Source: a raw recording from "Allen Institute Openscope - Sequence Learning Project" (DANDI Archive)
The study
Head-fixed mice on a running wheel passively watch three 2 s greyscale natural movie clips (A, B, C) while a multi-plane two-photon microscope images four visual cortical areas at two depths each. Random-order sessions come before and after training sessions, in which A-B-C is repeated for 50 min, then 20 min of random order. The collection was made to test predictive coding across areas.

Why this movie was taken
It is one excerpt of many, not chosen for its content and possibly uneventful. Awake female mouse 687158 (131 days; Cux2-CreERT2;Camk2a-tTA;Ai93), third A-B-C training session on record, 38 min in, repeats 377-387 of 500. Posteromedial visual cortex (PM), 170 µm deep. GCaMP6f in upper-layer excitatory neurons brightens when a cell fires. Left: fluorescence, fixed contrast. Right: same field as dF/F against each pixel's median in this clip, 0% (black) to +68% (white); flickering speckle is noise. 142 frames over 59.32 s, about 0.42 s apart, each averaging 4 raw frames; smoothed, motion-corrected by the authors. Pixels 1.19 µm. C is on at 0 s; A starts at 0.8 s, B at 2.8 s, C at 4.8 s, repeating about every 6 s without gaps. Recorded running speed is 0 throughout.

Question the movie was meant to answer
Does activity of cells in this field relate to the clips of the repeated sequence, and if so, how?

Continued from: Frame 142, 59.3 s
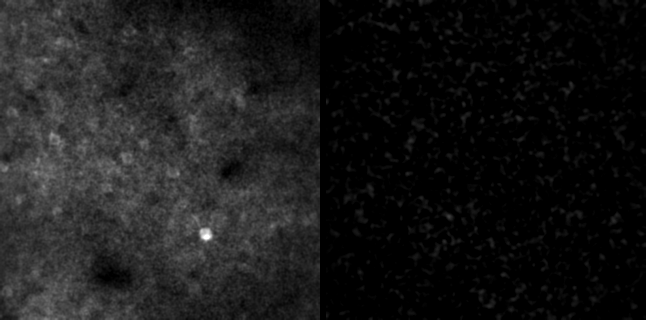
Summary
Layer 2/3 excitatory neurons in PM fire sparsely. Spikes let in calcium, GCaMP6f brightens, and pumps and buffers then clear the signal over about a second. Against a mostly quiet field, small groups took turns firing without a visible travelling front; the broadest neuropil rise (about 13%) came late in one A, at 32.4 s. The clearest recurring event was joint firing of the central-left soma and the ring cell beside the large gap, first seen 0.3–0.8 s into C, in the same seven of nine complete C clips (11.4, 17.2, 23.6, 29.4, 41.7, 47.5 and 53.4 s). Other partners varied: the right-side, upper-left and bottom cells all fired strongly with the pair only in the first two bursts (11.4, 17.7 s). The lower-left edge cell fired around C-to-A in the first seven cycles, then lapsed. A soma on the left burst early in A twice (7.2, 31.1 s). By 59.3 s the population was nearly silent.

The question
Yes, for a few cells. The central-left soma and ring cell repeatedly fired in C and never strongly in A or B, with clear misses at 4.8–6.8 s and 34.8–36.8 s. Cells with weaker but repeated phases fired late in A (8.0, 38.3, 50.1 s), late in B (10.5, 16.0, 40.4, 46.3 s) or around the last four C onsets. Of 129 active spots, about 14 kept their phase across the nine cycles better than shuffled data (5% false discovery rate); no population response marked each clip. Here fixed order cannot separate tuning, anticipation and learned timing. A random-order recording of the same field five days earlier, before training (rec_16015198, mouse running), helps. The central-left and ring cells fired there only in C, though often weakly, and stayed near baseline in all A, B and grey periods. The edge cell fired in all eight complete C clips, usually late, whether A, C or grey followed. C content can therefore drive these cells without learning; training may still change them. Temporally precise episodes with variable strength are also described in V1 for repeated movies (PMC8397750).

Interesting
1. The central-left soma and ring cell co-fired in every C response and missed the same C clips. They may share input or be connected. Confidence is high for co-firing and low for connection. Test trial-by-trial correlations after removing the mean C response, then stimulate one cell holographically.

2. The central-left soma often rose again 1.4–1.6 s into C (24.4, 30.3, 48.4, 54.3 s), so two moments of the clip may drive it. Its dendrites lit up when its soma signal was largest (11.4, 17.2, 41.7, 47.5 s) and hardly at 23.6 or 53.4 s. Burst strength may set how far back-propagating spikes raise dendritic calcium. Confidence is moderate, since noise also affects thin processes. Faster imaging with cell-attached recording would test both.

3. The lower-left edge cell stopped its C-to-A firing after about 38 s. Sideways motion is too small to explain this; adaptation, falling arousal or a slight depth change could. The early-A soma was also intermittent here, though in the first training session (rec_16015230) it fired early in nine of ten A clips. Confidence is low. Compare both across all 500 repeats with pupil size.

